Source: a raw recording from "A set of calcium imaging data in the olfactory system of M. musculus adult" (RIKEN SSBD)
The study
In vivo two-photon GCaMP imaging of the adult mouse olfactory system (sensory neuron cell bodies, their axon terminals in glomeruli, and mitral/tufted cells), comparing activity during nasal airflow and during odors.

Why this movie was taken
It is one of a series of short scans of the dorsal olfactory bulb in an anesthetized mouse, recording ongoing activity of mitral/tufted cell dendrites in glomeruli with GCaMP3 (brighter when calcium rises). No odor is listed; sniff times and the type of airflow are unknown. Both panels show the same 509 x 56 µm strip, 0.66 µm per pixel, enlarged 3x. Top: gray fluorescence, fixed contrast, lightly smoothed. Bottom: dF/F against the whole-movie mean, 5 µm blur: black no change, red +12%, yellow +32%, white +60% or more, blue -10%, cyan -20%. Colors therefore show deviation from the movie's own average, not from a resting baseline. Detector offset is not subtracted, and motion and bleaching are not corrected. 120 frames, 0.061 s apart, 0.0 to 7.3 s. No label identifies individual glomeruli or cells.

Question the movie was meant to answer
Without a listed odor, does calcium in mitral/tufted cell dendrites change over time, and if so where, and with what timing?

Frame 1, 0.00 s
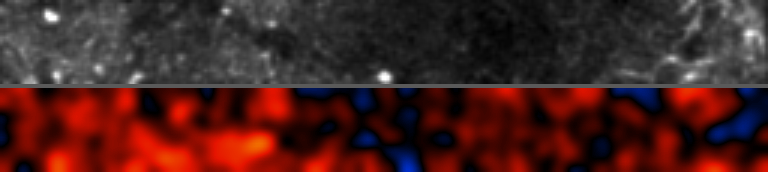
Mitral and tufted cells are the output neurons of the olfactory bulb. Each mitral cell, and most tufted cells, sends a primary dendrite into one glomerulus, where its tuft receives glutamate from sensory axons that share one odorant receptor, while periglomerular and short-axon cells shape that input. In other work, nasal airflow alone can drive these circuits, because many sensory neurons also respond to mechanical stimulation, and external tufted cells can burst intrinsically. The recording asks whether GCaMP3, which brightens as calcium enters active dendrites, reveals such activity without a listed odor.

The labelled tissue is uneven. Fine-textured neuropil with compact bright spots, probably small somata or dendrites cut in cross-section, fills one end; thread-like processes, probably dendrites, wind around dark gaps at the other; a dim stretch lies between. The finely textured neuropil may belong to one or more glomerular tufts, but no boundary is certain.

Calcium signal in that neuropil already sits above its movie average, strongest in a patch bordering the dim stretch, while the middle and the thread-like end are mixed and nearer average. The dendrites may be caught during or after a calcium rise, but one noisy frame cannot separate that from early fluorescence before bleaching, and it gives no timing.

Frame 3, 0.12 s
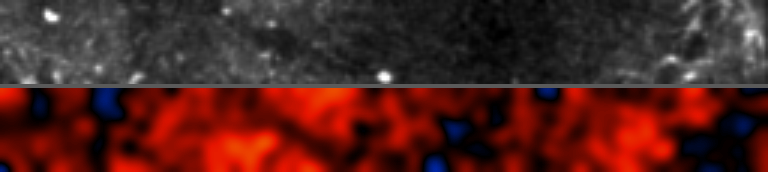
Calcium stays above its movie average in the neuropil patch bordering the dim stretch. Because the patch holds its place through three successive scans, a sustained signal is more likely there than the single-frame noise I allowed for earlier. GCaMP3 releases calcium over hundreds of milliseconds, so this is what dendrites would show during or shortly after a burst, although early fluorescence before bleaching would also persist this long.

The adjoining part of the dim stretch moves from near average to modestly above it and stays there for two scans. More dendrites may be joining, perhaps through shared sensory drive or neighbouring tufts, but weakly labelled tissue yields few photons and its ratio flickers easily. A patch beside the thread-like processes is elevated clearly only in the latest scan, so it needs confirmation. The labelled structures keep their positions, which argues against a large tissue shift. No propagation or sniff-locked timing can be read yet.

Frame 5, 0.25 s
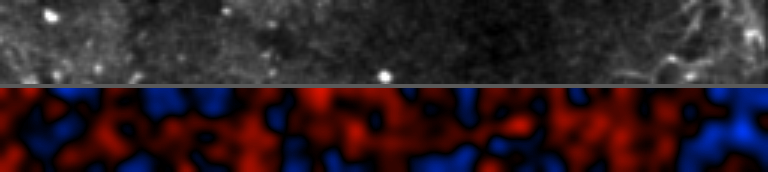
The dendrites' calcium signal falls back toward its movie average across much of the strip. The neuropil patch bordering the dim stretch peaks at 0.06 s, about 11% above average as a whole, weakens and breaks up by 0.18 s and is near average, about 2%, by 0.25 s. The patch beside the thread-like processes, which needed confirmation, stays raised for another scan before dropping, so it was probably more than single-frame noise. A lag of one 0.06 s scan is too short to establish an order between the two.

The tufts may be clearing calcium by pumping and buffering as excitation wanes. GCaMP3 lets go of calcium with a half-time of about 0.13 s at body temperature [PMC4630588], so a fall over 0.2 s, from a peak to a movie average that may lie above rest, is roughly what the indicator allows. Bleaching alone fits poorly, because the neuropil brightens before it dims. A small depth shift from breathing or heartbeat remains possible. The modest dip at the far thread-like end need not mean inhibition. A repeated rise in the same places would favour dendritic activity.

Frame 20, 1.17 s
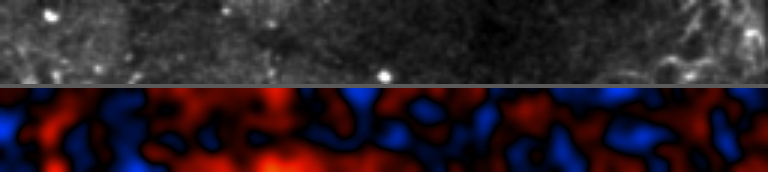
The dendrites of the neuropil brighten and dim at regular intervals, probably with breathing. After the opening decline, calcium signal across the neuropil end rises at about 0.37-0.43 s, 0.74 s and 1.10-1.17 s and dips near 0.6 and 1.0 s: three rises about 0.36 s apart, or close to 2.8 per second. Averaged over the neuropil each rise is small, roughly 2-5% above the movie average. Anesthetized rodents breathe at 2-4 Hz, and their sensory neurons, mitral cells and tufted cells follow that rhythm even without odor, partly through mechanical stimulation of the sensory neurons [PMC7378796]. Airflow-driven input is therefore a good candidate, and intrinsic bursting entrained by it another.

The swings are within the reach of GCaMP3, whose half-time of about 0.13 s would blunt each beat without erasing it. The neuropil bordering the dim stretch is raised again at 1.17 s, most strongly along one margin, as part of the third rise. The thread-like end brightens too, by about 5% at 0.80 s, without a clear second beat.

Breathing also moves tissue. The labelled processes shift sideways by less than 0.2 µm, too little to produce the swings, but movement in depth is not excluded. No spread is established.

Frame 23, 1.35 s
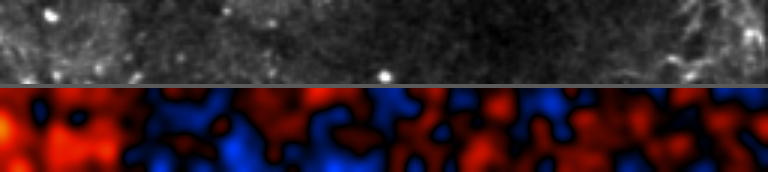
Dendrites in the outermost neuropil, at the end opposite the thread-like processes, are now probably taking up calcium together. Their signal is near average at 1.23 s, climbs first toward the cut edge at 1.29 s, and fills most of the patch by 1.35 s, about 8% above the movie average overall and roughly 10-25% in the strongest places. The rise stops near the border where this brighter, finely textured neuropil gives way to dimmer tissue, about 80 µm in. That size and edge suit a single glomerulus, whose mitral and tufted tufts share sensory input and can excite one another. The rise comes about one 0.36 s interval after the last weak rise, so it may be one airflow-linked beat to which these tufts respond much more strongly; an intrinsic tufted-cell burst could also start it.

The neighbouring neuropil stays mixed or below average and the thread-like end shows no comparable build-up, so a fluctuation across the whole field is unlikely. Sideways movement is too small to matter, though a local depth shift is not excluded. Three scans cannot establish spread within the patch. The neuropil bordering the dim stretch lost its 1.17 s rise by 1.23 s, as it did after the earlier beats.

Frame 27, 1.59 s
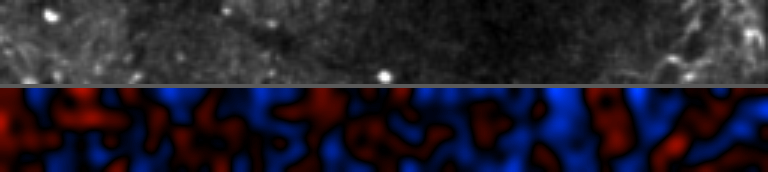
The dendrites in the outermost neuropil complete a brief calcium transient. Their signal is greatest and most even at 1.41 s, about 9% above the movie average across the patch, eases at 1.47 s, is weaker at 1.53 s and is mixed around the movie average by 1.59 s. The cut edge stays high for one scan longer than the rest.

This rise and stepwise fall, about 0.35 s in all, looks like a short burst followed by calcium clearance. It roughly halves every 0.12 s or so on the way down, if rest lies a few percent below the movie average, which matches the 0.13 s half-time of GCaMP3 [PMC4630588]. The indicator alone could set this decay, so the firing itself may have been briefer. The labelled structures keep their places, which argues against a sideways shift; depth movement is not excluded.

The transient largely respects the same border, with only weak, patchy rises beyond it, which supports a glomerular unit whose tufts are excited together. At this peak the patch rises far above its earlier beats of 2-4%, so one cycle of breathing may have recruited it unusually strongly. Sensory input and intrinsic tufted-cell bursting remain equally possible.

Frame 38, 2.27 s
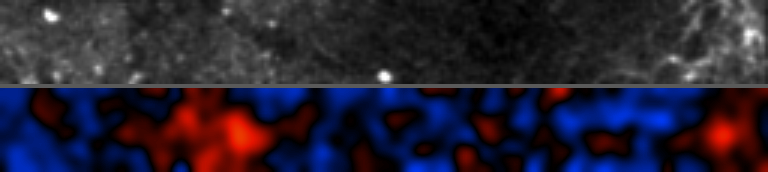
Dendrites in the neuropil between the outermost patch and the dim stretch are now probably taking up calcium together. Their signal is mixed or low at 2.02 s, clearly raised by 2.15 s, and greatest at 2.21-2.27 s, about 5-6% above the movie average over the area and roughly 20% at a focus near the dim stretch. The outermost neuropil stays below average meanwhile, so this is probably a second glomerular unit, about 90 µm wide, driven separately by its own sensory axons or tufted cells. Its limits match the finely textured tissue between the outermost border and the dim stretch.

The timing continues the breathing-rate rhythm: a weak rise in the outermost patch at 1.72-1.78 s spreads across the border by 1.84 s, and the strong one follows about 0.37 s later. Different glomeruli may thus respond strongly on different breaths, although the 1.84 s rise shows that the border does not separate them completely.

The dim tissue beside the thread-like processes is raised about 4% from 1.96 to 2.09 s and falls below average as the neuropil rises; the processes themselves stay raised until 2.27 s. Separate dendritic activity or slight tissue tilt could explain this opposite timing.

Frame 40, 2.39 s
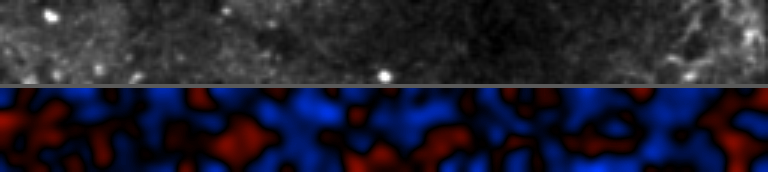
Dendrites in the neuropil beside the dim stretch are now coming down from their calcium rise. The signal weakens and breaks up at 2.33 s, and by 2.39 s little remains but a focus next to the dim stretch, roughly 10% above the movie average. That focus was also the strongest part at the peak, so it need not be a site that stays active longer. With its build-up from 2.15 s, the rise spans about 0.25 s. A brief burst followed by calcium clearance is therefore plausible, and the fall over about 0.18 s is compatible with GCaMP3's half-time of about 0.13 s.

The far thread-like processes also stay raised through 2.33 s, locally, and weaken by 2.39 s. Similar timing at opposite ends could mean shared input, such as airflow, but tissue movement in depth could produce it too; the dim tissue beside those processes is below average throughout, so the whole end does not join. The outermost neuropil shows only patchy, weak rises toward the cut edge, too small to call a second transient there.

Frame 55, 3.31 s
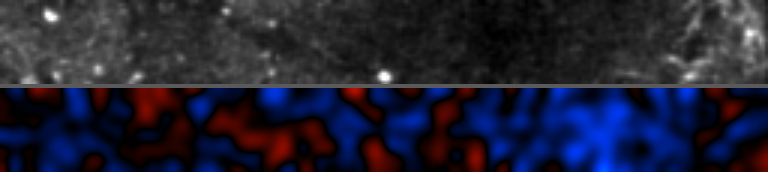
The dendrites settle into weak, regular fluctuation without another large transient. Signal rises at 2.45-2.58 s in both neuropil areas, by about 2-4% on average, again at 2.82-2.88 s, more faintly and mainly in the outermost patch, and at 3.19-3.25 s in the neuropil beside the dim stretch. These rises continue the spacing of about 0.36 s seen earlier, with dips near 2.75 and 3.05 s, so they are probably the small calcium response to each breath rather than noise, with breathing movement in depth as the main alternative.

The 2.5 s rise crosses the border I used to divide the neuropil. Neighbouring glomeruli may well share one breathing rhythm and still be driven separately during larger transients, so the crossing does not by itself join them into one unit. The outermost neuropil shows no strong repeat of its 1.35 s transient.

The dim tissue next to the thread-like processes falls about 4-5% below average at 3.25 and 3.31 s, locally about 10%, after being near average at 3.19 s. The drop covers tens of micrometres in both scans, so it is hard to blame on few photons alone. A slight depth change, or less excitation of dendrites there, could cause it; inhibition is not shown.

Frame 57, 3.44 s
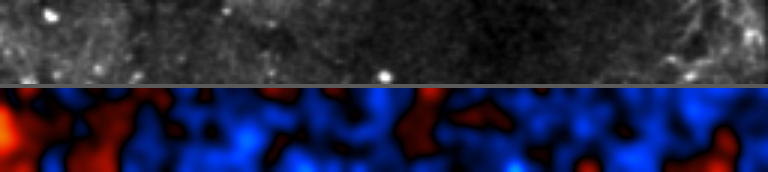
Dendrites in the outermost neuropil are probably starting a second calcium transient. Their signal is mixed or low at 3.31 s, rises slightly in patches at 3.37 s, and by 3.44 s is raised in two places: strongly at the cut edge, roughly 25% above the movie average at its peak, and more weakly in a band near the inner border. The tissue between them, about 25-50 µm in, has not risen. The rise again stops about 80 µm in, and most tissue beyond it is below average, so some of the same tufts are probably being re-excited, with the edge ahead of the rest.

The build-up comes about 2.1 s after the 1.35-1.41 s peak, close to six of the 0.36 s beats. A strong response on some breaths, slower airflow changes or an intrinsic tufted-cell burst could produce that spacing, but two events cannot establish a slower rhythm. The labelled structures hold their place to within 0.2 µm, so a sideways shift cannot account for the edge; movement in depth could still contribute.

The neuropil beside the dim stretch loses its modest rise and is about 5% below average by 3.44 s, as between earlier beats but more deeply.

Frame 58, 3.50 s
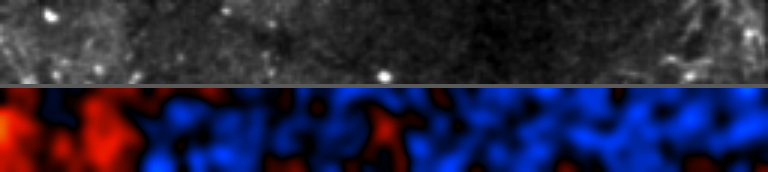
The dendrites in the outermost neuropil carry their second calcium transient to its peak. At 3.50 s the band facing the dimmer tissue climbs steeply, to about 7% above the movie average overall and roughly 15-20% in places, while the cut edge rises slightly further, to about 8%. The tissue between them is only about 2% up. The first transient was highest at the edge but raised the whole patch; this one has two separate foci, so either two groups of tufts in one glomerulus are recruited, or a second unit at the cut edge lies mostly outside the strip.

The edge led by about one scan at 3.44 s and both foci now stand high together. With 0.06 s scans and unrecruited tissue between them, this is not a spread from edge to border.

The rise again ends sharply, now 80-95 µm in, while most of the remaining strip, including the thread-like processes, sits below average. That contrast argues against a field-wide brightness change and strengthens the case for glomerular units on this side of the border, although local movement in depth is not excluded. The low signal elsewhere need not be inhibition. A small raised focus in the dim stretch has shifted between scans, so it is probably noise.

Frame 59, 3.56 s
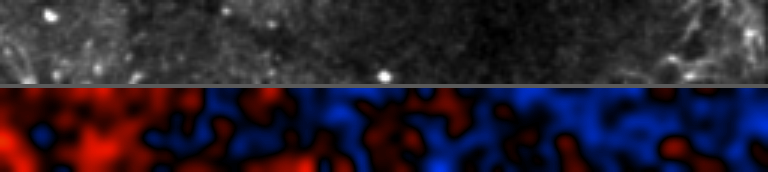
The dendrites in the outermost neuropil hold their second calcium transient for a third scan as it begins to ease. The cut edge falls from about 8 to 5% above the movie average, the band near the inner border stays at about 6-7%, and the tissue between is still only about 2% up. Weak signal now links the two foci, but the patch is not evenly filled. The edge rose first and falls first, which suits a group of tufts activated slightly earlier than those near the border.

The border is less sharp than at 3.50 s: weak rises now extend beyond it, with a separate raised strip in the adjoining neuropil. Neighbouring tufts may be joining through shared input, and such small rises recur there at the breathing-like rate, but one scan cannot show spread.

The dim tissue beside the thread-like processes is still about 3% below average, only less so, and the small raised focus at that end is no larger than earlier flicker. The low signal has lasted since 3.25 s, longer than single-scan noise would. A slow change in depth could contribute, but the frames do not establish one.

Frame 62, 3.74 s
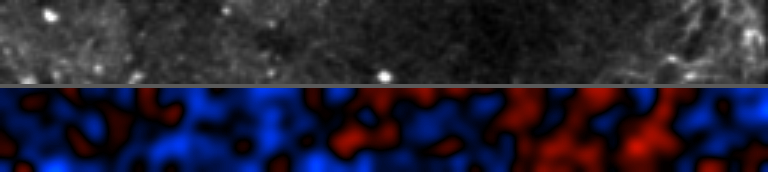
The dendrites in the outermost neuropil end their second calcium transient. Their signal is still raised but less even at 3.62 s, weak across most of the patch by 3.68 s, and mixed or slightly below the movie average by 3.74 s. Rise and stepwise fall again take about 0.35 s and stay within the same border, but this event is concentrated at the cut edge and near the inner border, whereas the first filled the patch. Overlapping groups of tufts are therefore probably firing a second short burst and then clearing calcium at a rate GCaMP3 can follow. If the roughly 2.1 s spacing is rhythmic, another rise is due near 5.5 s.

The neighbouring tufts I thought might be joining gave only shifting, short-lived rises.

Dim tissue beside the thread-like processes swings from about 6% below average at 3.50 s to 4% above at 3.68 s and is still raised at 3.74 s, over roughly 100 µm and with an abrupt limit where the brighter processes begin. So wide and bounded a change is unlikely to be photon noise. A separate dendritic group, active later than the outermost neuropil, is possible, but tissue tilt as the opposite end falls could also produce it. The far thread-like end stays mostly below average.

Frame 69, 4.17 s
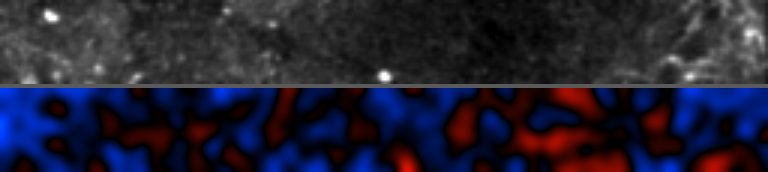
Dendrites in the neuropil next to the outermost patch show only a weak, brief rise that I cannot separate from their ongoing fluctuation. Their signal is about 4% below the movie average at 3.80 s, near average and patchily raised at 3.93 s, and raised at 4.05 s over about 40 µm, where it averages roughly 7% above; averaged over the wider neuropil the rise is only about 2%. At 4.11 s the raised area is smaller and has moved toward the outermost patch, and by 4.17 s it is broken up. The outermost neuropil is mostly below average meanwhile, so these tufts may be weakly excited on their own, but the evidence is much thinner than at 2.21 s.

The return from the 3.80 s dip falls near the next expected beat of the 0.36 s rhythm, and a small airflow-linked response is the simplest biological reading. Neither a repeated sequence after the outermost transient nor a distinct glomerular unit follows from it.

The dim tissue beside the thread-like processes falls back to average and below after 3.80 s and is patchily raised again at 4.17 s. Its earlier rise therefore lasted only about 0.2 s, and tilt remains as likely as a later-activated dendritic group.

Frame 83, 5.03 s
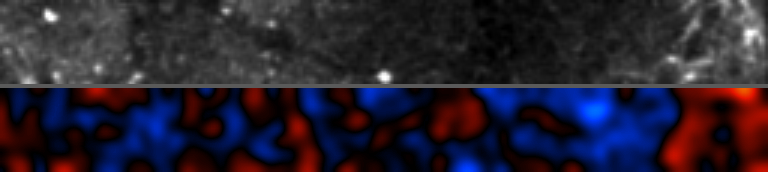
Dendrites in the outermost neuropil undergo a third calcium rise, weak across the patch and strong at the cut edge. A small focus appears there at 4.48 s; from 4.54 to 4.66 s most of the patch is raised about 2-5% above the movie average. The inner part then returns to average, while the edge climbs to about 10% by 4.78 s, locally 25-30% within about 35 µm. It fades to about 4% by 4.91 s and is mixed by 5.03 s. At the edge this is as large as the first transient and at least as long, so the edge probably belongs to tufts that can be active without the rest, perhaps of a neighbouring glomerulus lying mostly outside the strip.

Lateral tissue movement is too small, under 0.2 µm, to explain the rise, though depth movement is not excluded. Coming about 1.3 s after the second, it gives the 2.1 s rhythm no support. The short, patch-wide stage comes close to a beat of the faster rhythm.

The neuropil beside the dim stretch rises weakly from 4.29 to 4.48 s, too little to call a burst.

At 5.03 s the thread-like processes are raised about 10-20% in places over 65 µm, while adjoining dim tissue is low. These dendrites may be starting a transient, if the rise persists.

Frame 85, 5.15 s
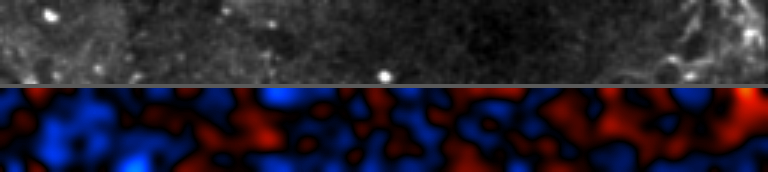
The dendrites at the thread-like end do not build the broad transient I thought might be starting. Their signal stays raised at 5.09 s but shrinks, and by 5.15 s the processes are mixed, with only a focus at the far end holding about 20-25% above the movie average. Because that focus keeps its place through three scans on a brightly labelled process, a few dendrites may be active there, perhaps from a glomerulus mostly outside the strip. It touches the strip's margin, but sideways shifts here stay below 0.2 µm, too small to brighten it that much; a change in depth is still possible.

The adjoining dim tissue swings from about 10-15% below average in places to roughly 10% above within 0.12 s. So quick a reversal over a wide area suits tilt or a depth change better than calcium, and weak labelling adds noise.

The outermost neuropil falls mostly below average by 5.15 s, after its third rise. That is the expected return after calcium clears, and the dip need not mean inhibition.

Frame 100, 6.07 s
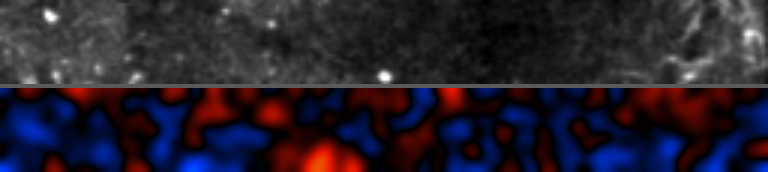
Dendrites at the cut edge of the outermost neuropil probably take up a little calcium again near the 5.5 s I predicted. Their signal is below the movie average at 5.28 s, about 5% above it at 5.46-5.52 s within roughly 35 µm of the edge, still raised there with patches beyond at 5.64 s, and mostly low by 5.77 s. The timing suits slow recurring drive, but this rise is about half as large as the earlier ones at the edge, and the 4.78 s rise falls between the expected times, so a slow rhythm remains unproven. The edge has now risen four times, twice largely without the inner tufts, which makes it the most repeatedly active part of the strip.

The far thread-like focus persists through 5.40 s, the whole end drops below average by 5.64 s, and a focus returns at 5.77 s. Sideways shifts are too small to explain this, so intermittent activity of a few dendrites or movement in depth remain.

The junction of neuropil and dim stretch rises weakly at about 5.71-5.77 s, fades by 5.89 s, and rises again at 6.01-6.07 s, to about 20-30% at its strongest over roughly 60 µm. The two rises are close to one 0.36 s beat apart. To count as a separate burst, the stronger one must persist.

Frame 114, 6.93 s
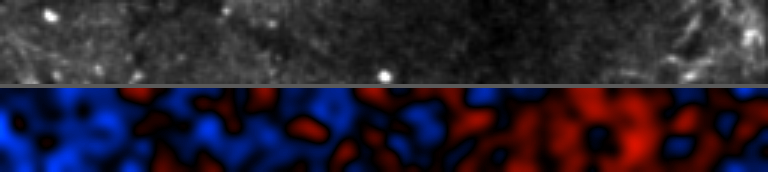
Dendrites in the dim tissue beside the thread-like processes brighten twice, and are now raised again. At 6.26-6.32 s this tissue rises to about 4-6% above the movie average, its largest rise since the opening of the recording, over roughly 100 µm and with an abrupt limit at the brighter processes; by 6.44 s it is back at average. It is raised again from 6.63 s, about 2-3%, and reaches about 5% by 6.93 s, locally 15-20%; at 6.81 s the processes themselves join. These repeats within one boundary strengthen the case for a dendritic group of its own, though weak labelling limits it.

The rise where the neuropil meets the dim stretch does persist, at about 3-4% through 6.20 s, fades by 6.32 s, and the area is about 3-4% below average by 6.56-6.63 s. Lasting about 0.25 s, it could be a weak burst, but its peak moves across the strip, so tissue movement or noise is not excluded.

The outermost neuropil stays mostly below average. Slow tilt could raise one end and lower the other; bleaching could lower the neuropil but not explain the rise. The low neuropil need not be inhibited, because earlier transients raise its movie average.

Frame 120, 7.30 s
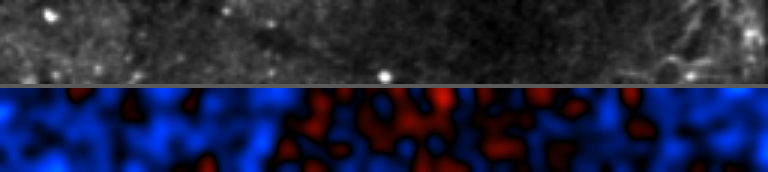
The dendrites end the recording without another large transient. Signal in the dim tissue beside the thread-like processes stays raised through 7.05 s, then breaks up by 7.12 s. Having lasted about 0.4 s within a steady boundary, it could be a weak dendritic rise, but its shape shifts, the processes do not consistently join and photons are few.

The neuropil next to the outermost patch is raised by about 2% at 7.12 and 7.18 s and low by 7.24 s. Small and brief, this resembles the beats seen since the start and falls where the 0.36 s rhythm would place one, so the dendrites probably still follow breathing. The outermost tufts stay low meanwhile, which weakly supports the border about 80 µm in.

By 7.30 s both ends average about 5% below the movie average. The outermost neuropil has drifted down by roughly 0.5% per second while the dim tissue crept up, so slow depth change or fewer bursts joins bleaching as a cause; inhibition is not shown.

The 1.4 and 3.5 s transients in the outermost neuropil, and the 4.78 s rise at its edge, remain the best local evidence for ongoing activity. A 2.1 s rhythm would next peak near 7.6 s, after the movie ends, so that slow rhythm stays unproven.

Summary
Mitral and tufted cells carry the olfactory bulb's output. Their dendritic tufts receive sensory axon input within glomeruli, and GCaMP3 brightens as calcium enters active dendrites. In other work, breathing drives these circuits without odor, and anesthetized rodents breathe at 2-4 Hz [PMC7378796]; external tufted cells can also burst intrinsically.

Here the neuropil peaks at 0.06 s and falls by 0.25 s, its onset unseen. Much of it then brightens and dims weakly about 2.8 times per second. Larger rises ride on this rhythm. Dendrites in the outermost neuropil, about 80 µm wide, are active together at 1.23-1.59 s, and at 3.37-3.74 s mainly in two places, the cut edge and a band near the inner border. The edge rises again, as strongly, at 4.78 s and more weakly at 5.5 s. Neighbouring neuropil, about 90 µm wide, rises on its own at 2.15-2.27 s. Dim tissue beside the thread-like processes rises near 3.68, 6.32 and 6.93 s, less certainly. Both ends finish about 5% below average.

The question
The movie answers largely yes for change and place. Without a listed odor, calcium probably changes in the outermost neuropil (about 9% above the movie average at 1.41 s, locally 10-25%), at its cut edge (four rises, to 8-10% in three of them) and in the neighbouring neuropil (about 6% at 2.21 s). Each rise lasts about 0.25-0.4 s and is largely confined to its own area.

Timing has two scales. A beat near 2.8 Hz, about 1.5% either way on average, runs through the neuropil for the whole recording and is nearly absent at the cut edge and in the middle of the dim stretch. It matches breathing, and the tissue moves sideways by about 0.04 µm at the same rate. The larger rises follow no proven rhythm. Without a breathing record, airflow cannot be separated from entrained intrinsic bursting. Sideways movement is too small to explain the changes, but movement in depth is not excluded.

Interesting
1. The neuropil divides into areas that vary together, about 0-85 and 95-185 µm from the cut end, with the border at a visible change of texture. They probably are glomerular units, though the edge can act without the inner tufts and weak rises cross the border at 1.84 and 2.5 s. Confidence is moderate. Odor mapping of the same field, or a label for sensory axons, would test it.

2. The beat near 2.8 Hz may be each breath's airflow exciting the tufts. In another recording of this series, one glomerulus swings about 7% either way at 2.9 Hz while its neighbour hardly does, so GCaMP3 can follow such a rhythm. Here the inner part of the outermost neuropil leads the neighbouring unit by about 0.05 s, which suggests glomerulus-specific timing. Confidence is moderate that the beat is breathing and moderate to low that it is mainly calcium. Logging respiration, blocking nasal airflow and imaging a calcium-insensitive red protein would test it.

3. The outermost neuropil sometimes falls as dim tissue beside the thread-like processes rises (3.62-3.74 s) or stays raised (6.63-6.93 s). Separate units, or inhibition between them, could do this, but the opposition is weak over the whole recording and tissue tilt is at least as likely. Confidence is low. Longer recordings with depth control, then blockade of inhibition, would test it.

